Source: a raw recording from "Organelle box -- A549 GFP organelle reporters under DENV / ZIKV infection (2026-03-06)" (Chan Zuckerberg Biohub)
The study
Live A549 human lung adenocarcinoma cells, each well carrying one GFP-tagged organelle marker, were imaged in 3D every 6 h on a spinning-disk confocal, in two uninfected wells, one Dengue-infected well and one Zika-infected well per marker.

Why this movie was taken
It is one field of many in a systematic collection, not chosen for what it shows, and may be uneventful. This is Zika well D1 (8 fields with this marker). Left: GFP-tagged MAP4, a microtubule marker, as a maximum projection that may not span the cells' whole depth. Right: label-free phase, one plane, reconstructed from brightfield. Scale 0.353 µm per pixel. Only 4 frames, at 0, 6, 12 and 18 h after the first; filming began a few hours after virus was added, exact delay and dose not given. No channel reports which cells are infected. Cells can move, divide or detach unseen between frames. Fluorescence is reduced in size, with gamma 0.7 and fixed contrast; the brightest parts can saturate. Bleaching, drift and focus are uncorrected. Fields of one well may overlap and are not independent replicates.

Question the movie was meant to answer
Do the MAP4-GFP pattern, cell shape or cell number change over 18 h in the Zika-infected well, and how does this compare with the uninfected and Dengue wells?

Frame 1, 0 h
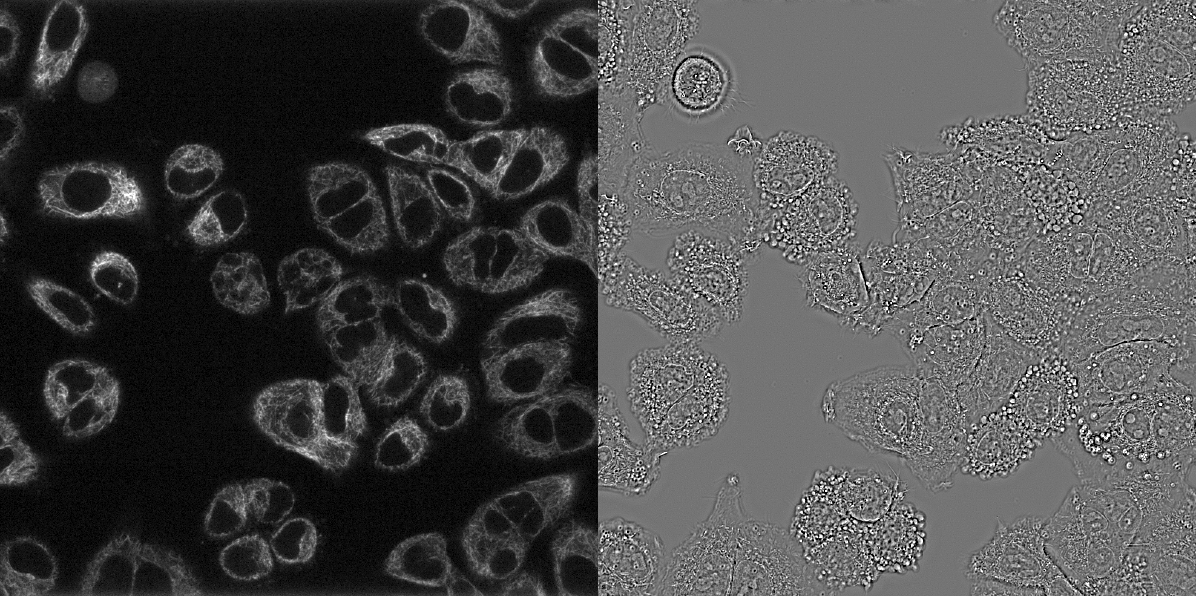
A549 cells are epithelial cells whose microtubules position the nucleus and organelles, carry vesicles and, at division, rebuild into a spindle. MAP4 binds along microtubule walls and stabilises them, so MAP4-GFP reports the decorated network. Zika virus replicates on remodelled ER membranes; in infected A549 cells, earlier work found these gathered on one side of the nucleus with a microtubule cage around both [PMC13288479]. The movie asks whether such remodelling, or cell loss, appears here over 18 h.

At the start, nearly all cells are attached and in interphase. They form a patchy sheet with cell-free gaps, and fine filaments wrap dark, MAP4-free nuclei. Several cells concentrate filaments on one side of the nucleus, which could be the normal centrosome–Golgi region or an early viral effect; infection is unmarked, so this frame cannot decide. Some contain two nuclear voids split by a microtubule-rich strip, suggesting binucleate or deeply lobed nuclei. Two neighbours have networks pushed aside by many rounded voids, probably vacuoles or droplets, and phase shows granule-laden cells elsewhere. One rounded cell has dim, mostly diffuse MAP4 and no clear spindle, but its smooth outline and radiating retraction fibres make mitosis more likely than death. Phase outlines extend beyond the filaments, so the projection probably misses the thin basal margins.

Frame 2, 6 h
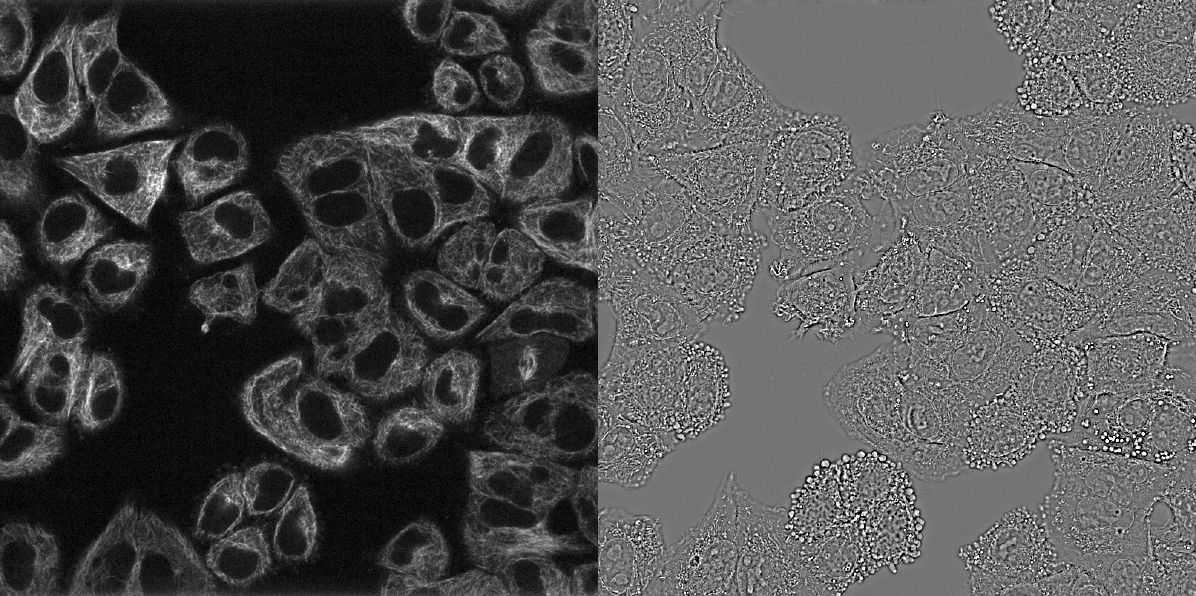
Over these 6 h the cells spread moderately and closed ranks, with no obvious loss. Phase shows the gaps narrowing, cell cover rising from about 74% to 81% of the field. On the side where cells were sparse, compact round or oval profiles became broader and angular, their MAP4-decorated microtubules now running in straight arrays into the corners. Much of that broadening is probably a change in imaged depth: the MAP4 footprint grew about 40%, far more than phase cover, and it jumped similarly in uninfected and Dengue fields.

The cell cycle is still running: one cell inside the sheet has diffuse, dim MAP4 around a bright, compact bundle, most likely a mitotic spindle. The earlier rounded cell is gone, and adjacent, well-spread cells lie near its place. It may have divided and reattached, though unseen detachment fits too.

Some nuclei are indented beside dense MAP4. A centrosome–Golgi region or viral replication site could each do this. One vacuolated neighbour remains small, now with a knob-ended process, and the granule-laden cluster persists, so any stress looks local.

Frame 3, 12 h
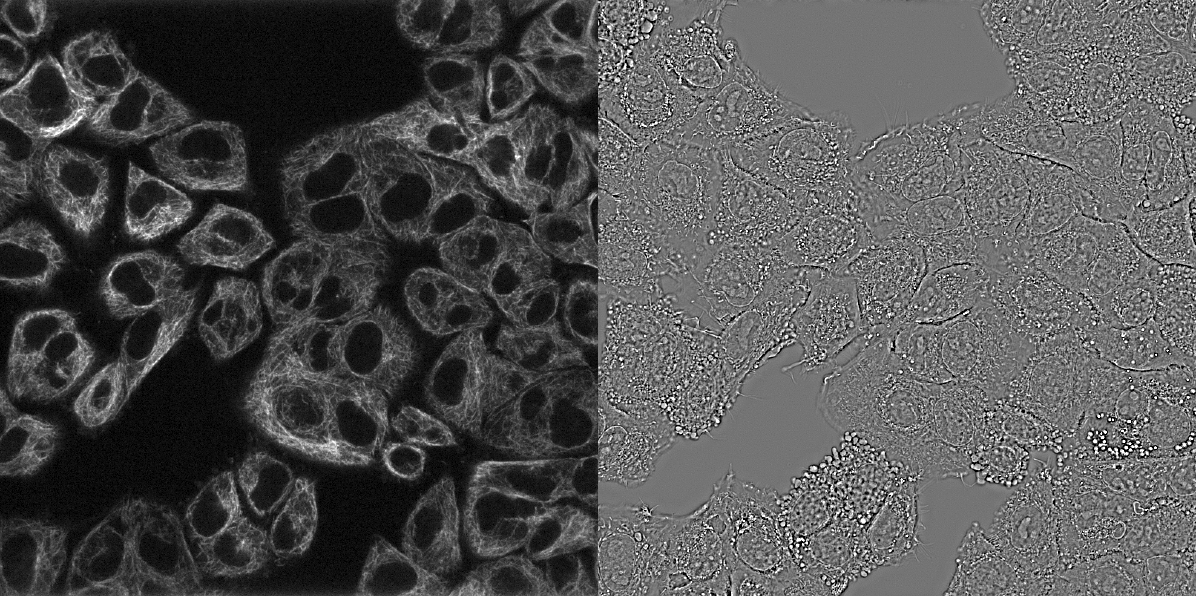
The cells keep migrating and closing ranks, without visible mass rounding or loss. Phase shows the gap between the sparser group and the main sheet largely bridged, and one cell there stretches long parallel MAP4-decorated arrays, as a polarised, moving cell would. The spindle is gone and interphase networks fill that area, consistent with completed mitosis, although the daughters cannot be identified. The small vacuolated cell has lost its knob and now abuts its neighbours with its voids intact, so it looks viable.

Several cells now show a clearer pattern: beside an indented nucleus, curved filaments border a rounded zone where MAP4 is sparser. Zika replication compartments are known to make the nucleus bean-shaped and gain a microtubule cage, in astrocytoma cells within 12–24 h of infection [PMC8699624], so this is suggestive. But some cells already had such zones at 6 h, a Golgi region or a nuclear lobe could look similar, and an uninfected field at this time also has an indented nucleus, there beside a bright filament aster. Without an infection marker, the viral reading remains a guess. The granule-laden cluster persists.

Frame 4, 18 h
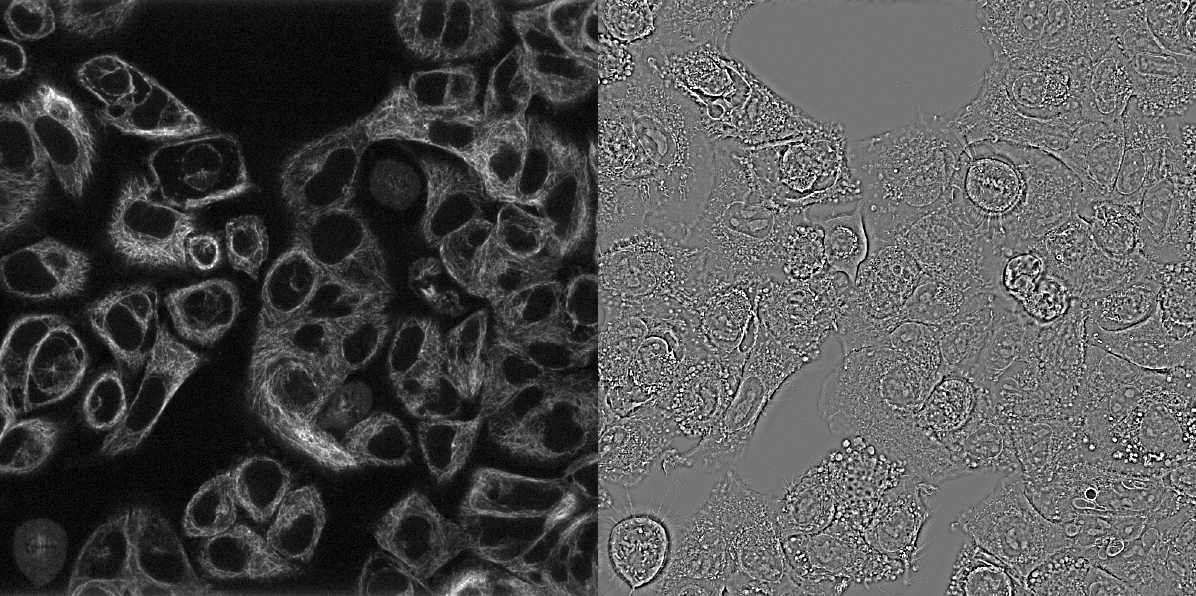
Several cells have now reorganised their interphase microtubules, the strongest change of the movie. In one cell beside the large gap, MAP4-decorated filaments have left most of the cytoplasm, where the signal fell by over 90% from an ordinary network at 12 h. They remain as thick bundles under the cell edge and a fine shell, about 12 by 19 µm, around a body that phase shows as granular. The shell seems to enclose the nucleus plus an adjoining crescent with a small focus. A nearby cell has an aster-like focus inside a rounded zone. This strengthens the case for Zika remodelling, since infected A549 cells are known to form a microtubule cage around nucleus and replication sites [PMC13288479], but ER swelling or general stress could also clear filaments. Neighbours keep ordinary networks, as uneven infection might produce.

Three rounded cells have dim MAP4. Two have retraction fibres and a central band in phase, and in one a dark plate lies between two faint MAP4 lobes, as in metaphase, so cells still enter division; the third is unclear. Two lobed, refractile bodies with clumped MAP4 lie near where an ordinary oval cell was, perhaps the first visible death. Without an infection marker, none of this can be assigned to Zika cell by cell.

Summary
A549 cells use microtubules to hold their shape, position the nucleus and organelles, and build spindles; MAP4-GFP reports the microtubules it decorates. At 0 h the cells formed a patchy sheet with mostly ordinary interphase networks around dark nuclei. By 6 h the sparser cells had spread somewhat, with straight filament arrays in their corners, and one cell carried a probable spindle. By 12 h that spindle had gone and migrating cells had largely bridged the gap to the main sheet. Some cells had a MAP4-poor zone beside an indented nucleus. At 18 h several cells had reorganised their microtubules; the clearest had lost filaments from most of the cytoplasm, keeping bundles at the cell edge and a shell that probably encloses the nucleus and a neighbouring zone, while neighbours kept ordinary networks. Rounded, probably mitotic cells show that cells still entered division, and two refractile bodies suggest limited death. Zika is known to build microtubule cages around its replication sites, including in A549 cells [PMC13288479], so infection is a plausible cause of the late change.

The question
The MAP4 pattern changes: faint perinuclear zones at 6–12 h and clear reorganisation of several cells at 18 h, which focus or bleaching alone would not readily produce because neighbours keep dense networks. Cell shape changes too, through spreading and closer packing, with phase cover rising from about 74% to 88% of the field. That rise is not a Zika effect, since cover also grew in uninfected and Dengue fields, and the large MAP4 broadening between 0 and 6 h occurred in every field compared, so it is probably mostly imaging depth. Cell number shows no obvious loss, but I made no count, and cells moving in or out of the field would confuse one. In a small comparison by eye, another field of this Zika well also had shells and cleared cells at 18 h, while one field from each uninfected well and two Dengue fields lacked this hollowed form, although one Dengue field had a heavily vacuolated cell. This favours Zika as the cause. It rests on one Zika well with infected cells unmarked, so it is an association, not proof.

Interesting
1. In the clearest cell at 18 h, MAP4 forms a shell around a body that is granular in phase, and a neighbour has an aster-like focus. In Zika-infected astrocytoma cells, the centrosome sits at the core of a ring-shaped replication compartment inside a microtubule cage [PMC8699624], which would fit; stress-swollen ER is the alternative. Clearing is fairly certain, its cause is not. Staining for double-stranded RNA, viral NS3, pericentrin and tubulin would test this, and show whether microtubules or only MAP4 were lost.

2. Rounded cells at 0 and 18 h have dim MAP4, while a flatter cell at 6 h has a bright spindle. A projection that misses most of the spindle is the likelier reason: one dim cell shows faint lobes either side of a dark plate, and an uninfected field also has a dim rounded cell. Mitotic weakening of MAP4's grip on microtubules, reported for frog MAP4 [PMC7479186], could add to it. Full-depth stacks every few minutes with a DNA marker would tell, and show whether mitosis is delayed.

3. A compact group of about four cells stays together for 18 h, rich in granules and poorly spread, with ordinary networks. It may be a lipid-laden clone. Persistence is clear, identity uncertain; lipid-droplet dye and lineage tracking would test it.

